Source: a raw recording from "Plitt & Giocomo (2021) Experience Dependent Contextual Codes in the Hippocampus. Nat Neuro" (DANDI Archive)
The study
Head-fixed mice run virtual linear tracks whose appearance blends between two extremes (morph 0 and 1) during two-photon imaging of hippocampal CA1. The authors ask how prior experience shapes the way CA1 represents position and context.

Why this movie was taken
It is one of many sessions, not chosen for what it shows. Awake male R5 (CaMKII-cre hemizygous) is a 'rare morph' mouse, trained largely on the extremes. Excitatory neurons of the CA1 pyramidal layer express GCaMP6f (AAV1-CAG-FLEX), brighter as calcium rises with firing. Left: fluorescence. Right: same field, rise above each pixel's clip median divided by local noise; active cells are bright spots, fine speckle is noise. The clip is a 0-44.95 s excerpt, 140 frames about 0.32 s apart, each averaging 5 raw frames, with 2x2 binning, rigid alignment and smoothing over neighbouring frames, so fast events are blurred. Scale not recorded; view may be rotated or mirrored. Lap 46 (morph 0) 2.8-34.4 s; lap 47 (morph 1) from 38.4 s to past the end; reward 22.8 s (363 cm); lick bouts 10.5-15.3 and 16.4-24.2 s; near-stationary about 22-28 s, otherwise mostly running.

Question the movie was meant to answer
Which cells in the field become active, and when, relative to track position, track type, running and reward?

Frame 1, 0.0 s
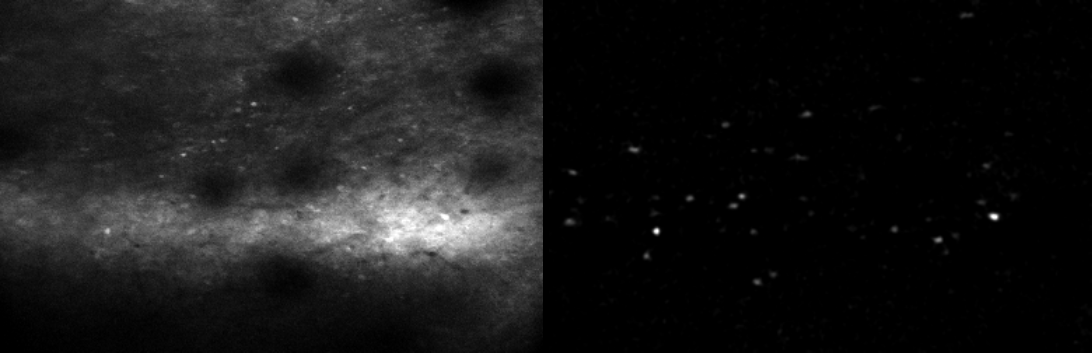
The tissue is dorsal CA1 of an awake mouse, where pyramidal neurons pack their cell bodies into a thin layer and send dendrites out to either side. The bright GCaMP6f band is most likely that layer cutting through the imaging plane, and the streaked tissue flanking it on one side is probably dendrites and axons. The dark round patches are probably blood vessels or their shadows.

In CA1 generally, entorhinal and CA3 inputs drive sparse subsets of pyramidal cells, and many become place cells that fire in a limited stretch of track. Spikes and dendritic events let calcium in, so GCaMP6f brightens quickly and fades over several hundred milliseconds. The experiment probes whether the active subset changes between morph 0 and morph 1, as remapping would predict, and how running and reward shape it.

Lap 46 has not begun: the animal is between laps but already running, at about 41 cm/s, so this is not a resting baseline. The network is sparsely active: two compact sources in the band stand well above their own medians, probably somata, while a dozen or more weaker ones are scattered around. Some elongated sources outside the band may be dendrites. Most of the labelled tissue stays near baseline. A single frame cannot tie any of these cells to position or context.

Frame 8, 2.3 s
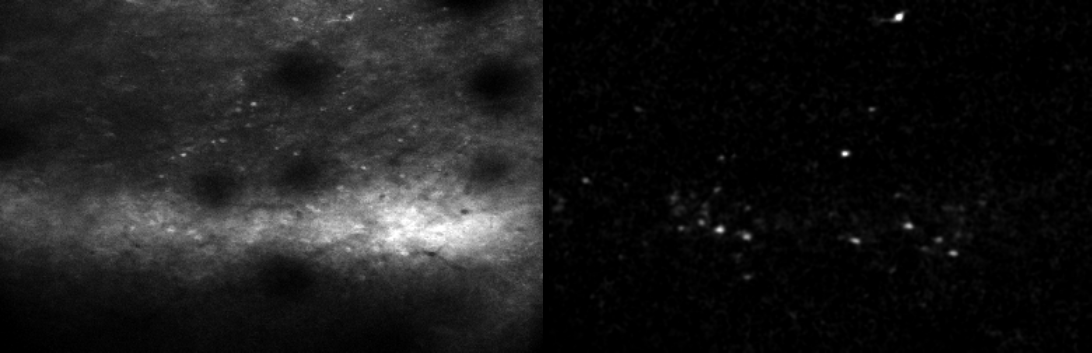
CA1 replaces nearly its whole active set during the couple of seconds before lap 46, while the mouse is already running. The two strong sources in the band, and most of the weaker ones, dim by 0.6 s and are gone by 1.3 s, about as fast as GCaMP6f decays once firing stops.

A different group then rises in staggered order. A source beside the band flares only briefly, peaking at 1.0 s and almost gone by 1.6 s. Two compact sources on the streaked side are active by 1.3 s: one fades by 2.3 s, while the other dips and brightens again, suggesting renewed firing. Far from the layer, an elongated source appears at 1.6 s and climbs through 2.3 s, also visible in raw fluorescence; it is probably a dendrite. Several probable somata in the band strengthen last, with a diffuse glow along the layer.

These cells may carry running, between-lap or track-start signals, but one pass cannot show that. The fine texture of the tissue stays the same throughout, so a large focal shift is unlikely to explain the turnover, and the layer's glow is more likely calcium in densely packed fine processes.

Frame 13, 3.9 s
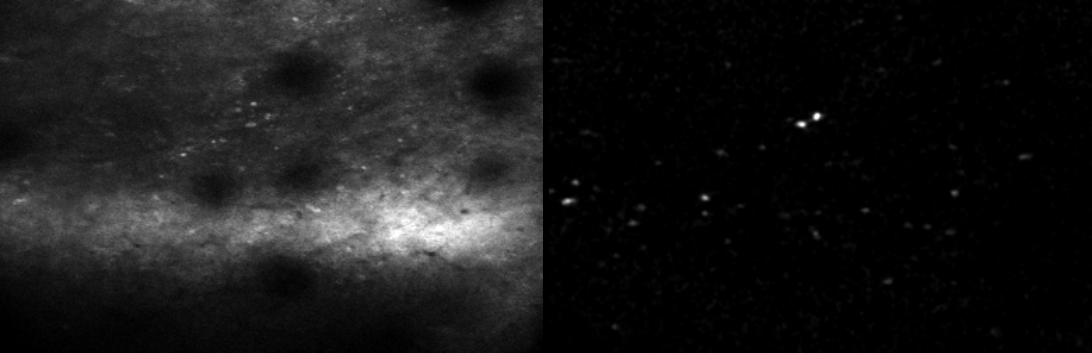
CA1 hands activity to another small set of cells as lap 46 begins at about 2.8 s. The band somata active before the lap peak by 2.6 s and are mostly gone by 3.2 s. The distal probable dendrite and the earlier compact source on the streaked side fade with them, as does the band's diffuse glow. This points to shared input, because the tissue's fine texture does not change as it would in a large focal slip.

The replacements rise in sequence. One probable soma in the band appears at 2.6 s, stays strong to 3.2 s, then decays as its neighbour rises. On the streaked side, one of an adjacent pair brightens from 2.9 s and the other follows a frame later; both remain strong at 3.9 s and show in raw fluorescence. They may be two cells or segments of one dendrite.

A faint branched source beyond the band's other side, perhaps a dendritic arbor, flares at 2.6–2.9 s. The staggering fits cells tuned to successive early positions, but lap onset or running could also drive it.

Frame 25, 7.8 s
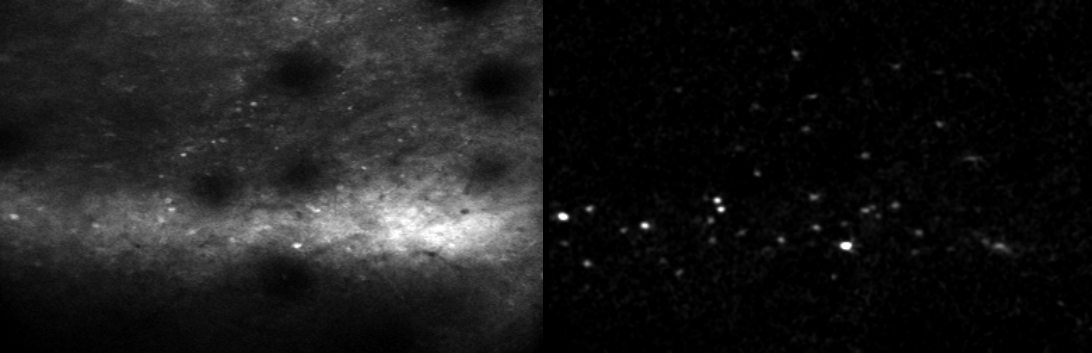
CA1 keeps passing activity between small groups of cells as the mouse moves into lap 46, and by 7.8 s the strongest transients have shifted from the streaked side into the pyramidal band. The adjacent pair stays bright to 4.5 s, then both members dim together by 5.2 s. This common decay fits one dendrite or shared input, but does not exclude two cells.

Weaker sources on the streaked side follow at 5.2–6.5 s. Meanwhile, a strong source with a faint process-like tail fires at 5.8–6.5 s and fades by 7.1 s. It sits within a dark patch at the band's edge, so that patch is probably a shadow from an overlying vessel rather than a vessel filling the plane.

Two probable band somata peak near 7.1 s and dim as several others brighten by 7.8 s. The sequence precedes licking and reward, and fits successive place fields, though running could contribute and a slight focal shift may add to the late, broader rise.

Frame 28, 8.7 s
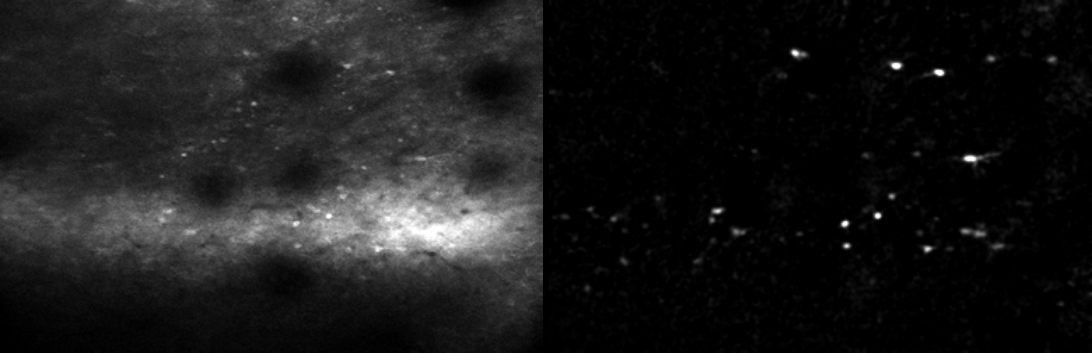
CA1 recruits more cells as the mouse brakes from about 37 cm/s, including a near-synchronous group on the streaked side, while activity within the pyramidal band passes between neighbours. The number of strongly active sources roughly doubles between 7.8 and 8.1 s. Three compact sources far from the layer, barely visible at 7.8 s, rise together by 8.1 s and stay strong through 8.7 s, also brightening in raw fluorescence. They lie almost in line, and one has a thin tail pointing toward the next. They could be segments of one dendrite crossing the plane, or separate cells or dendrites sharing input; frame smoothing hides any fast order among them.

Nearer the band, another source climbs more gradually and reveals fine branches, probably a dendritic branch point or a displaced cell with its processes.

In the band, the strongest probable soma fades as two nearby ones rise by 8.1 s and hold, while those farther along the layer decay. The tissue shifts slightly in the plane from about 8.4 s, perhaps with the braking, but this opposite timing means movement alone cannot explain the turnover. Licking and reward have not begun. Successive place fields or the slowing itself remain plausible drivers.

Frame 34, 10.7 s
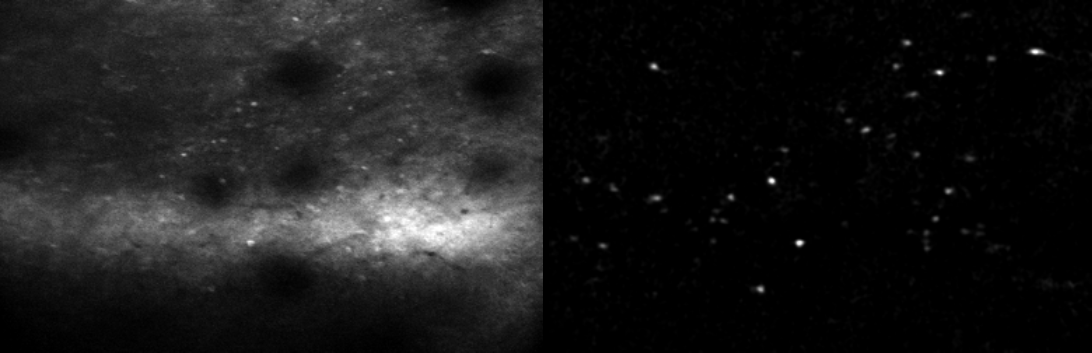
CA1 swaps most of its active set again, and the cells that shared a rise now part ways. The three distal sources fade together by 9.4 s, but only the tailed one re-brightens, from 9.7 s. That weakens the earlier idea of a single dendrite and favours separate cells or independently driven branches.

The branched source nearer the band loses its fine processes first, while its core lasts to about 10 s. Thin dendrites clear calcium faster in general, though they may simply sink below the noise sooner. Farther out, another source flares at 9.7 s with processes radiating both ways, probably a displaced neuron or dendritic branch point, and is fading by 10.7 s. A faint arbor beyond the band's other side glows at 9.4–10.0 s.

Near the band, the earlier somata decay as one source beside a vessel shadow climbs to a 10.0–10.7 s plateau. Most of these rises precede licking at 10.5 s; a band soma that brightens sharply by 10.7 s cannot be separated from lick onset.

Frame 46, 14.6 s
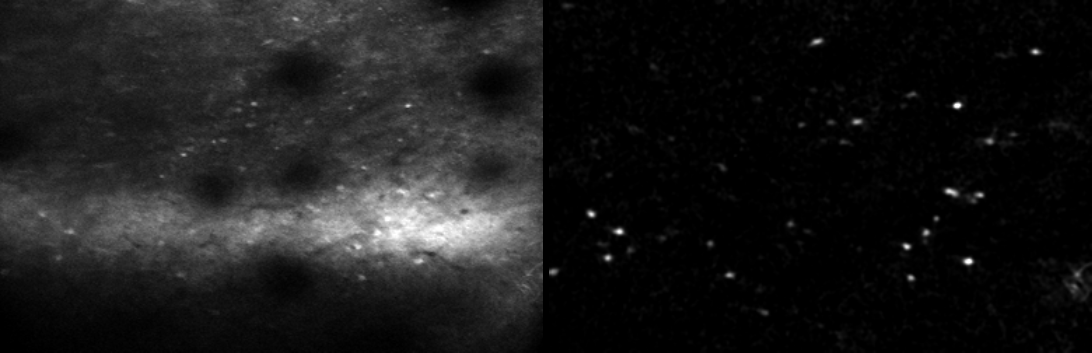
CA1 keeps turning over its active set during the first lick bout, well before reward, although the mouse is creeping along at only about 9–10 cm/s. The band soma that rose near lick onset fades by 12.0 s although licking continues, so it is not simply signalling ongoing licking.

The tailed distal source is silent by 12.0 s. The farther source that flared with radiating processes at 9.7 s fires again instead: it recovers by 12.0 s and peaks at 12.6 s, bright in raw fluorescence with processes lit on both sides. The processes fade first while the core decays through 14.6 s. This is probably a burst or dendritic spike in a displaced neuron or at a branch point. Two such events some 30 cm apart on the track argue against a single sharp place response. A nearby compact source instead climbs from 11.6 s and stays strong past 14 s, longer than one GCaMP6f decay, implying continued firing.

At the band's edge, one probable soma holds from 12.0 to 13.3 s before its neighbour takes over. Several band somata rise by 13.9 s, and others follow by 14.6 s. A diffuse signal beyond the band grows from 12.9 s and looks arbor-like by 14.6 s, so shared input or a slight focal shift may contribute. Successive place fields remain plausible, but licking and slow running are confounded with position.

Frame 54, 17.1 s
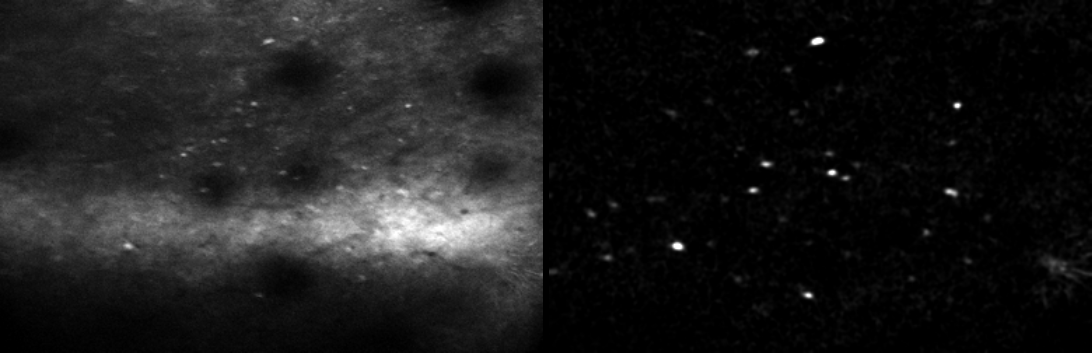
CA1 retires most of the band group from the first lick bout and builds a new set before reward. The band somata peak at 14.6–14.9 s, then dim by 15.5 s as licking pauses. The arbor-like signal beyond the band flares and fades with them, which fits shared input, though a slight focal shift remains possible.

Individual cells do not simply follow licking. One source far from the layer climbs from 14.9 s and stays intense through 17.1 s, clear in raw fluorescence, so it probably keeps firing across the lick pause. A companion beside it fades by 16.8 s. A band soma rises from 15.8 s, before licking resumes at 16.4 s, and strengthens through 17.1 s.

After resumption, an earlier compact source on the streaked side re-brightens and others appear beside the vessel shadows and beyond the band. These could reflect licking, movement or the approach to reward, as well as position.

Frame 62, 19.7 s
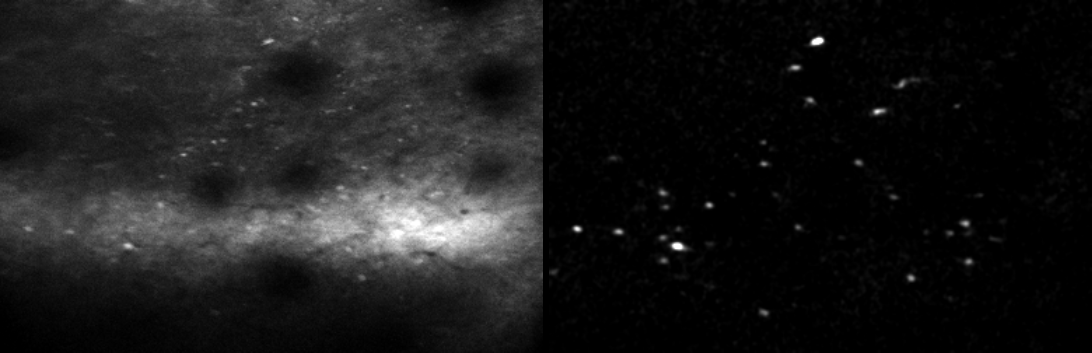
CA1 rebuilds its active set before reward while licking continues, and two close neighbours at the band's edge begin to alternate. The persistent band soma dims from 17.8 to 18.4 s as an elongated neighbour beside it lights up at 18.1–18.4 s, so the pair together look like a streak. The neighbour then fades while the first soma is intense again by 19.4 s. The fine texture of the surrounding tissue does not change over these frames, so this is more likely a second cell or process firing than the plane slipping. An arbor at the end of the band and several compact sources fade by 18.1 s.

Other cells keep their own timing. One band soma is strong at 18.1–18.4 s and then weakens, while another climbs to a peak at 18.8 s and decays through 19.7 s. The far-distal source stays intense throughout, implying sustained firing or calcium entry, as a neighbour strengthens from 17.5 s. A compact source and a branched, probably dendritic one appear on the streaked side by 19.7 s. Place fields near the reward zone are plausible, but anticipation, licking and slow running remain confounded.

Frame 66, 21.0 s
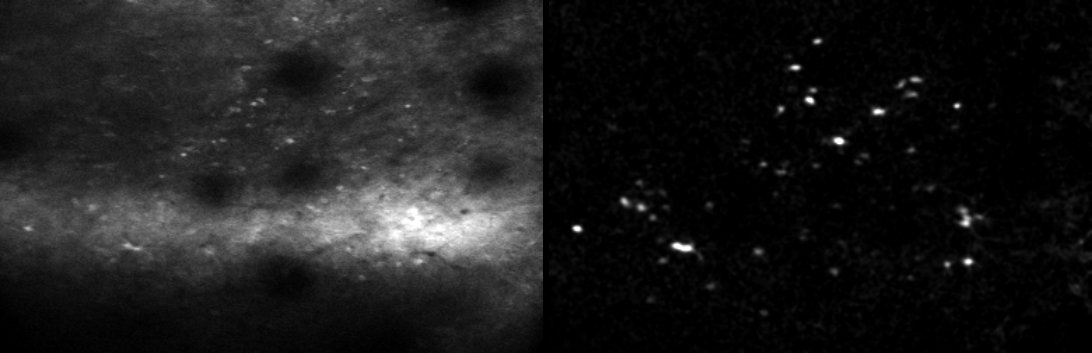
CA1 shifts activity toward a new group on the streaked side in the last two seconds before reward, and the number of active cells climbs steeply. The far-distal source, intense since about 15 s, starts dimming by 20.4 s and is weak by 21.0 s, so its prolonged firing is probably ending before reward and before licking stops. Two neighbours closer to the layer strengthen over the same period, and another source rises from 20.4 s to become one of the brightest by 21.0 s, also clear in raw fluorescence. These opposite trends favour cell-specific firing.

In the band, the elongated neighbour of the persistent soma fires again from 20.7 s, and this time both members of the pair are intense by 21.0 s. Another active spot becomes lobed, with a faint process, probably as adjacent sources join it. The tissue's fine texture holds steady at 20.4 s, so these shape changes look like neighbours or processes being recruited rather than a slip of the plane. Place fields near reward, anticipation and slow running remain possible drivers; reward delivery cannot explain these rises.

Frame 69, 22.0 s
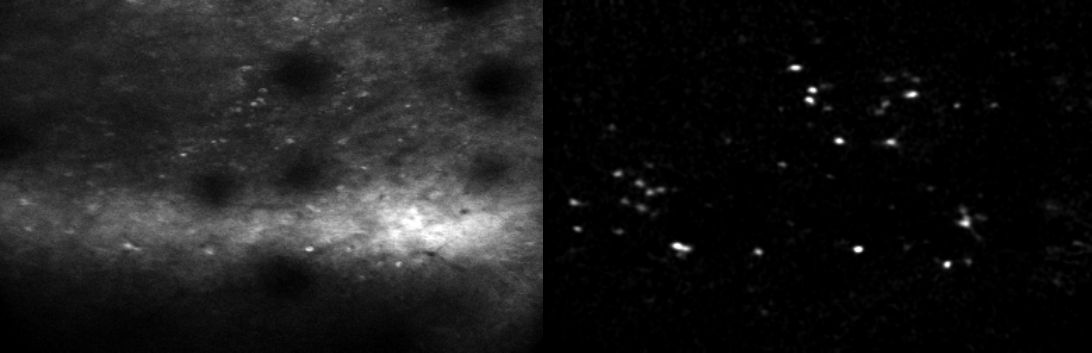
CA1 hands activity between neighbouring cells in the last second before reward, as the mouse comes off its slow approach, at about 13 cm/s, and is about to stop. At the band's edge, one probable soma fades from 21.3 s and is nearly gone by 22.0 s, while the one beside it rises sharply by 21.3 s and stays strong. Farther along that edge, another appears faintly at 21.3 s and is intense from 21.7 s, clear in raw fluorescence.

On the streaked side, one source decays as a neighbour climbs from 21.3 s and holds, and a source with short processes, perhaps a dendritic branch point, emerges at 21.7 s. These opposite changes occur within stable outlines, favouring cell-specific firing over a change of focus, although small sources at the band's far end still shuffle.

Reward has not arrived, so position near the reward zone, anticipation, licking and slowing remain possible drivers.

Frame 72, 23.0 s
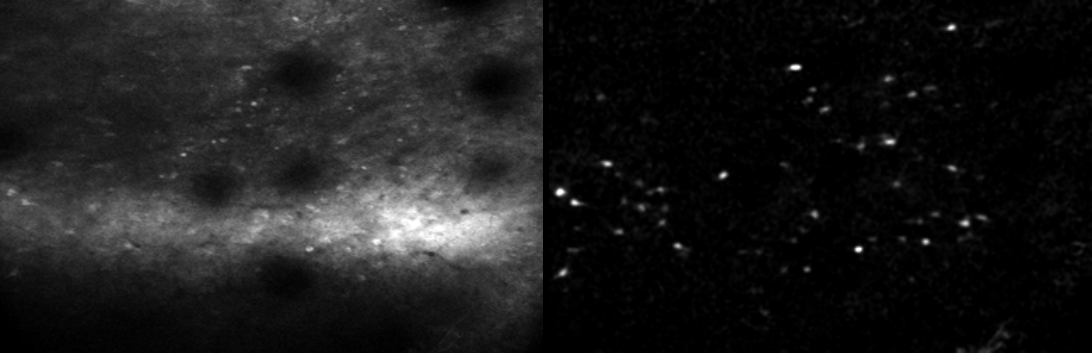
CA1 lets much of its approach-to-reward group go quiet as the mouse nears standstill, while a smaller set keeps firing and another joins around reward at 22.8 s. One band-edge soma halves by 22.3 s and is nearly gone by 22.6 s. Others along that edge, a source on the streaked side and an adjacent pair there fade more gradually, as GCaMP6f would after firing slows or stops. A branched source in the band loses its processes by 22.6 s, but its core persists.

One band-edge soma stays intense throughout, and a far-distal source brightens by 22.3 s and holds, so stopping does not silence every cell. A streaked-side source emerges from 22.3 s and another in the band strengthens by 22.6 s, both too early to be reward responses. Several sources, including an arbor beyond the band, are clear only at 23.0 s. Frame smoothing prevents ordering these against reward; immobility, continued licking and place near reward are equally plausible. Mostly stable outlines argue against a large focal slip.

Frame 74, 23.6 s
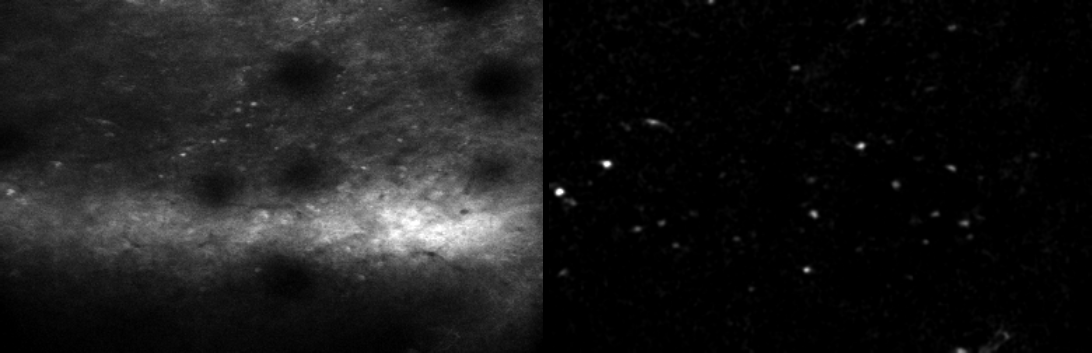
CA1 quiets further in the first second after reward, while the mouse stands nearly still and keeps licking. A band-edge soma still intense at 23.0 s drops sharply by 23.3 s and is almost gone by 23.6 s, and the far-distal source dims over the same frames. Their decay fits GCaMP6f clearing after firing stops, so neither cell follows the ongoing licking.

A few cells go the other way. On the streaked side, one source strengthens by 23.3 s as its neighbour fades, and another near the band's end becomes intense and holds. A probable soma beside the vessel shadow beyond the band also brightens. A thin curved process, probably a dendrite, lights up far from the layer by 23.3 s and persists.

Several of these sources were already faint at 23.0 s, so reward may not have triggered them; immobility or place near reward could. Elsewhere, CA1 often reactivates cell groups in brief ripples at rest, but in head-fixed rats ripples are suppressed just after water delivery and by small movements (PMC12303588), so the quiet here is not out of place; ripples themselves cannot be seen in this recording.

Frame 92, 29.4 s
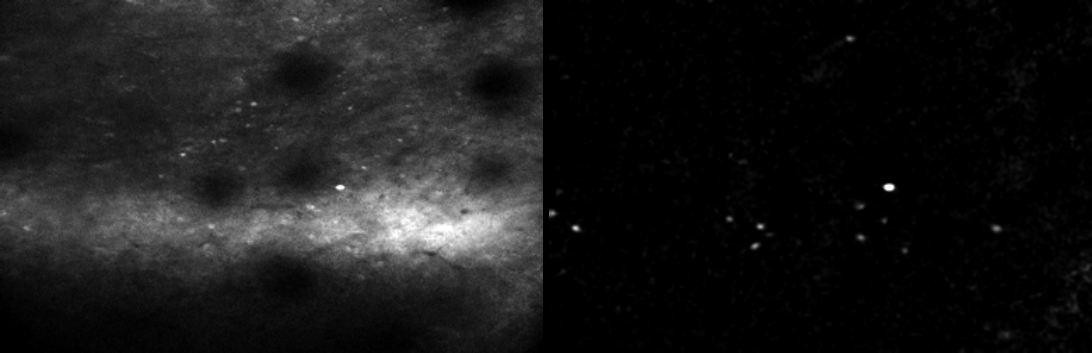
CA1 falls to its sparsest activity so far as licking ends and the mouse stands still, then recruits a small group together before the mouse has left the spot. Most of the post-reward group is gone by 24.3 s. One compact source at the band's edge, probably a soma, then fires on its own at 24.3–24.9 s.

Other cells take turns during the stop: a band source with a short process flares at 25.5 s, different band somata by 26.5 s, and a tailed distal source, probably a dendrite, by 27.2 s. Track position stays at 366 cm, so successive place fields cannot explain this turnover.

The band-edge cell, dark by 25.5 s, fires again from 28.5 s, clear in raw fluorescence, and about seven other sources brighten with it by 28.8 s, including the tailed distal one and others that had been active near 26.8 s. Most weaken again by 29.4 s, while the band-edge cell stays intense. Such a brief, near-synchronous recruitment fits reactivation of the kind known at rest, unproven without ripple recordings, or preparation to move. The mouse averages only 4 cm/s here and has not advanced, so neither sustained running nor a place field beyond the reward can explain it.

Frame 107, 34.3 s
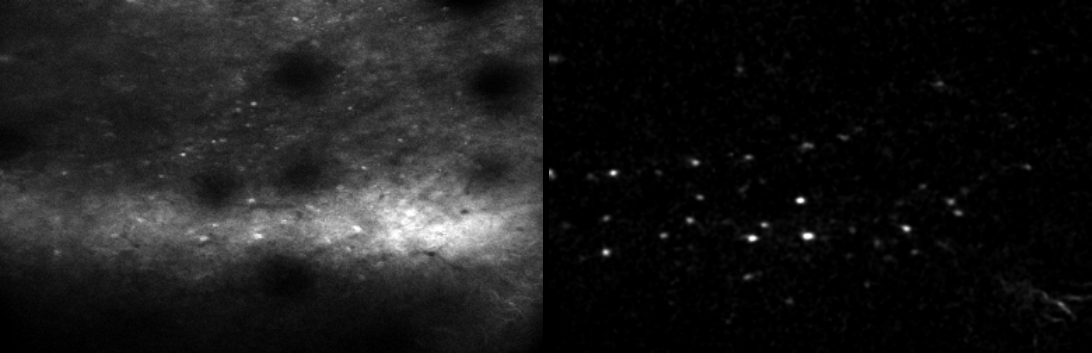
CA1 hands activity from the post-stop cells to scattered streaked-side sources, then to band somata, as the mouse speeds up and runs out lap 46. The band-edge cell stays intense to 30.7 s, weakens by 31.0 s and is gone by 31.7 s, just as the mouse pulls away from its stopping place. It began firing before the mouse left, so it fits the stopping place, immobility or the launch better than running or a field past the reward.

Far from the layer, one source flares from 29.8 s and a neighbour joins by 30.1 s, with fine, branching processes between and around them. The processes vanish by 31.0 s and the first core outlasts the other. This is probably a burst or dendritic spike, in connected dendrites of one neuron or in two co-driven cells. The first source is the one that flared at 9.7 and 12.6 s, much earlier on the track, so it has no single place field on this lap.

Streaked-side sources then take turns, and one at the layer's edge peaks at 32.7 s. Few remain strong at 33.6 s, before several band somata brighten by 34.3 s. Fibres beyond the band, faint from 32.7 s, strengthen alongside them, as an arbor-like signal did around 14.6 s. Shared input or a recurring focal shift could explain that pairing. No licking or reward accompanies these changes.

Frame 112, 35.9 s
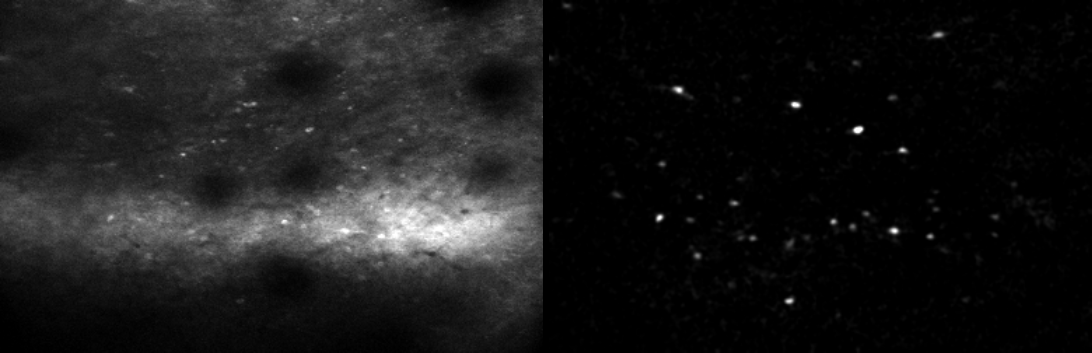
CA1 keeps replacing its active cells after lap 46 ends at about 34.4 s, so this turnover does not depend on position along the visible track, although the mouse is still running at about 36 cm/s. Two of the strongest band somata fade first, one by 34.9 s and the other by about 35.5 s, at a pace consistent with GCaMP6f decay. Others in the band rise at 34.6–35.2 s and then weaken, while a probable soma beside the vessel shadow beyond the band brightens by 34.9 s and stays active.

On the streaked side, three sources switch on in turn: one by 34.9 s, a second at 35.2–35.6 s, and a third with a short tail, probably a dendrite, by 35.9 s. The first two stay bright, implying continued firing.

The fibres beyond the band fade by about 35 s while several band somata strengthen, weakening the earlier link between them. The stagger favours cell-specific activity. Lap-end signals, elapsed time or distance run all remain possible drivers; in other virtual-track work, reward-anchored CA1 sequences extend sparsely into the zone between laps (PMC12229899). The steady running makes rest-like reactivation unlikely.

